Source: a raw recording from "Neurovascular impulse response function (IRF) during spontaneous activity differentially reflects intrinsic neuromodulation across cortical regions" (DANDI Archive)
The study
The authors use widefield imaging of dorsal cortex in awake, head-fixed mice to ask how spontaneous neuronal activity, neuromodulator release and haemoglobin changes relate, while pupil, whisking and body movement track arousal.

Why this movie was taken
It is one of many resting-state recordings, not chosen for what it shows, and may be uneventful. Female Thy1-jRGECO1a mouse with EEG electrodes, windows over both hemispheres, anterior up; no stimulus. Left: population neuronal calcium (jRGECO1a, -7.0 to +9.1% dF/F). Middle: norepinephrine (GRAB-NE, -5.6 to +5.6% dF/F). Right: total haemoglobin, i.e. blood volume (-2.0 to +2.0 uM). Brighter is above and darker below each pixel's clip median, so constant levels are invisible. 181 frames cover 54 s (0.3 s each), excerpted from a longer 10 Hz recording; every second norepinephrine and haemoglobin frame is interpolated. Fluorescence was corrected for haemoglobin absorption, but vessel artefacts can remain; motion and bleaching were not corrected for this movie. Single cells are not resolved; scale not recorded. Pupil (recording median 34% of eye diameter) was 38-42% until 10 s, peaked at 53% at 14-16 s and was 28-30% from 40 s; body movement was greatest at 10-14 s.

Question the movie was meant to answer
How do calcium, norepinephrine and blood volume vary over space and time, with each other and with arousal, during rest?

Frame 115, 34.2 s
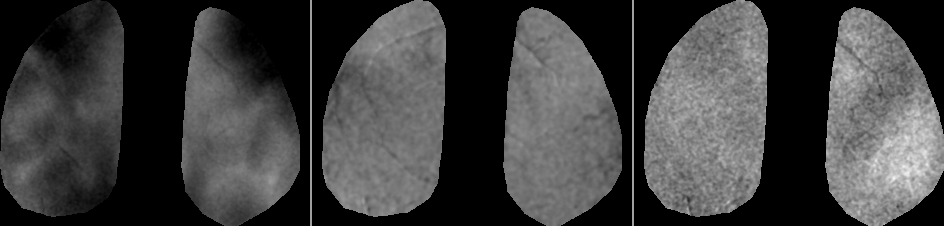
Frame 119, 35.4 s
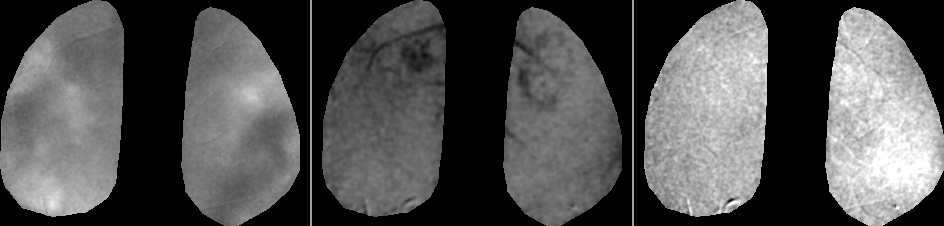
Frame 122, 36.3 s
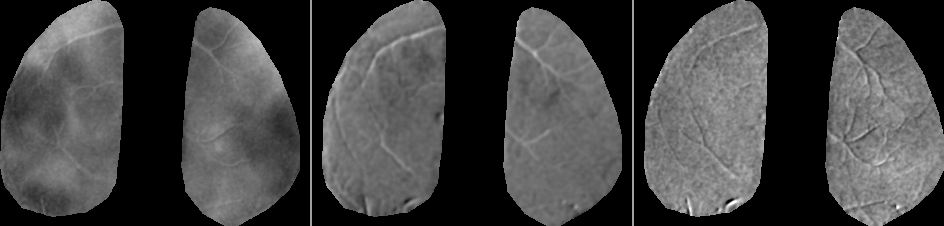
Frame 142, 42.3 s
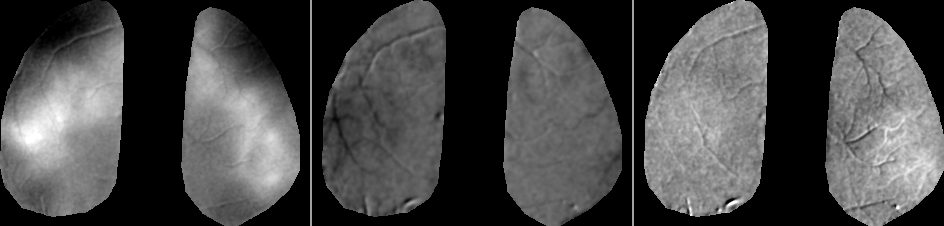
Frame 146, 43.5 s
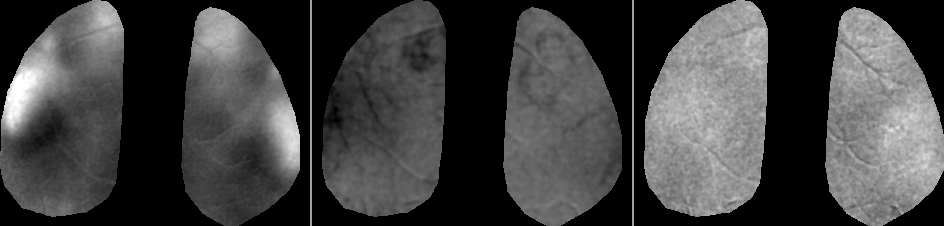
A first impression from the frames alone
Anterior cortex repeatedly falls into deep, mirrored troughs as the pupil becomes small. Seen: anterior cortex becomes deeply low during strong lateral activity at 33.9 s, stays low at 34.2 s, and is low again during the broad bilateral band at 42.3 s and the left lateral burst at 49.2 s. At 46.2 s a left anterior trough occurs without a comparable lateral burst. Such deep anterior troughs are not evident in the sheets before about 32 s. Established: local silent periods can occur in quiet wakefulness and drowsiness. Inference: anterior networks may enter local OFF periods as arousal falls, partly independent of the lateral burst rather than simply inhibited by it.

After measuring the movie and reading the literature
Front brain dips cluster when arousal is low
In one recording of a resting mouse, calcium signal at the front of both hemispheres dipped deeply and together 13 times after the pupil shrank and twice before, but one equally deep dip came with a large pupil, and a second recording of the same mouse shows the dips with only a weak link to pupil size.

The decisive tests could not be run: EEG at each trough, and trough rate against pupil over whole sessions. Whether these dips are neuronal OFF periods is untested; what follows is calcium.

Seen: in this movie anterolateral cortex drops below -3.5% dF/F 13 times after 31 s and twice before, reaching -6.4%, and in 13 of 13 late troughs both hemispheres are below -3%. The frames named by the first reader are real.

The stated contrast fails. Frames 54-58 hold an equally deep bilateral trough at pupil 49-53%, just after movement. It is a single episode that also involves lateral cortex, but a small pupil is not necessary. Nor is the change purely anterior: every region fluctuates more late, anterolateral cortex most. Peaks grow as well as troughs.

The second recording of this mouse repeats the mirrored anterior troughs, with a weak pupil link: 11 below -2.5% in 31 s at smaller pupil against 3 in 23 s at larger, but 3 against 2 at -3.5%. Three recordings of two other mice show no comparable low-pupil troughs, and normalised trough rates show no consistent pupil dependence in five calcium movies. The claim is therefore limited to one mouse.

On independence from lateral bursts, the evidence went against the first reader in this movie. Nine of 13 late troughs have at least one lateral side active, against 32% expected (p 0.003-0.014), while four have neither. In the second movie it is 3 of 11, at chance. Sampling at 0.3 s cannot separate inhibition from a travelling wave.

Anterior-lateral correlation falls at small pupil in both clips of this mouse, also without frames of global arousal change (0.41 to -0.15; 0.52 to 0.20). In two recordings of another mouse the apparent fall is explained by such global change, and in a third mouse it is reversed.

Processing: median subtraction and slow decline of all regions exaggerate late depth, and a stricter high-pass leaves few troughs below -3. Keeping every third 10 Hz frame could alias faster rhythms; 7 of 14 runs are one frame. Neither readily explains mirrored areal dips, and haemoglobin and norepinephrine do not track them. The 54 s excerpt holds one fall of arousal, so pupil and time are confounded.

Best explanation (inference, about 0.5): larger slow fluctuations in a drowsy state. The nearest opened paper, PMC5648115, shows anterior-posterior opposed slow calcium activity under anaesthesia; what remains is a possible unanaesthetized case in one mouse. The source paper could not be found.

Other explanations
1. Anterior lows tied to lateral bursts (push-pull inhibition, or one travelling wave seen at two phases), about 0.25. For: in this movie 9 of 13 late troughs have at least one lateral side above +1.5% against 32% of late frames (permutation p 0.003, circular shift 0.014); both sides 4 of 13 (12% base, p 0.04/0.08); mean lateral +0.9 (p 0.03). Against: 4 of 13 have neither side high; in rec_16137886 only 3 of 11 have a lateral side high (23% base, p 0.48). 0.3 s sampling cannot order cause and effect.
2. Post-arousal or arousal-unrelated low phases, about 0.15. For: f54-58, and f30/f72 of rec_16137886 at large pupil. Against: most late troughs recur for 20 s in a still animal.
3. Display, drift, aliasing, vessel or motion artefact, about 0.1. Drift deepens late values; 3.3 Hz sampling of a 10 Hz record can alias faster rhythms and half the runs are one frame. Against: 13 of 13 mirrored, areal shape, little NE or haemoglobin correlation.
The first reader's 'partly independent of the lateral burst' is contradicted in this movie by the 9 of 13 and compatible with the second movie.

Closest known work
Nearest opened: PMC5648115 (passages): widefield GCaMP delta band (0.4-4 Hz) with anterior-posterior correlated/anticorrelated structure under ketamine/xylazine, lost in wakefulness. Same: anterior cortex separates, mirrored, in a low-arousal state. Differs: anaesthesia, no pupil, partner region posterior. Left as new: only that similar anterior lows appear in two clips of one unanaesthetized mouse, which may have been drowsy or asleep.
PMC7758730 (opened): smaller pupil, more 3-6 Hz power, mostly global; above this movie's Nyquist.
PMC5401891 (opened): slow-wave motifs during recovery from anaesthesia; cites local slow waves in resting wakefulness.
PMC11209646 (opened): regional voltage-pupil coupling; no discrete troughs.
PMC7758068 (opened): head-fixed mice often sleep with eyes open.
PMC5883328 and PMC8853659 (opened): arousal effects differ by area; no anterior troughs in the passages read.
PMC4686423, PMC12632314 (abstracts only): induced local slow waves or OFF periods.

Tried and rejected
Rejected: small pupil as necessary (f54-58); drift as the sole cause; vessel or haemoglobin crosstalk; vessel motion (though that index scales with brightness); duplicate frames. Dropped from my first draft: general anterior-lateral uncoupling across mice (vanishes in calm frames), and 'lateral activity at troughs is not above chance', which used a different ROI and 7 troughs; with all 13 it is above chance in this movie. The earlier 'four- to fivefold' power rise included the arousal bout and is replaced by ROI values.

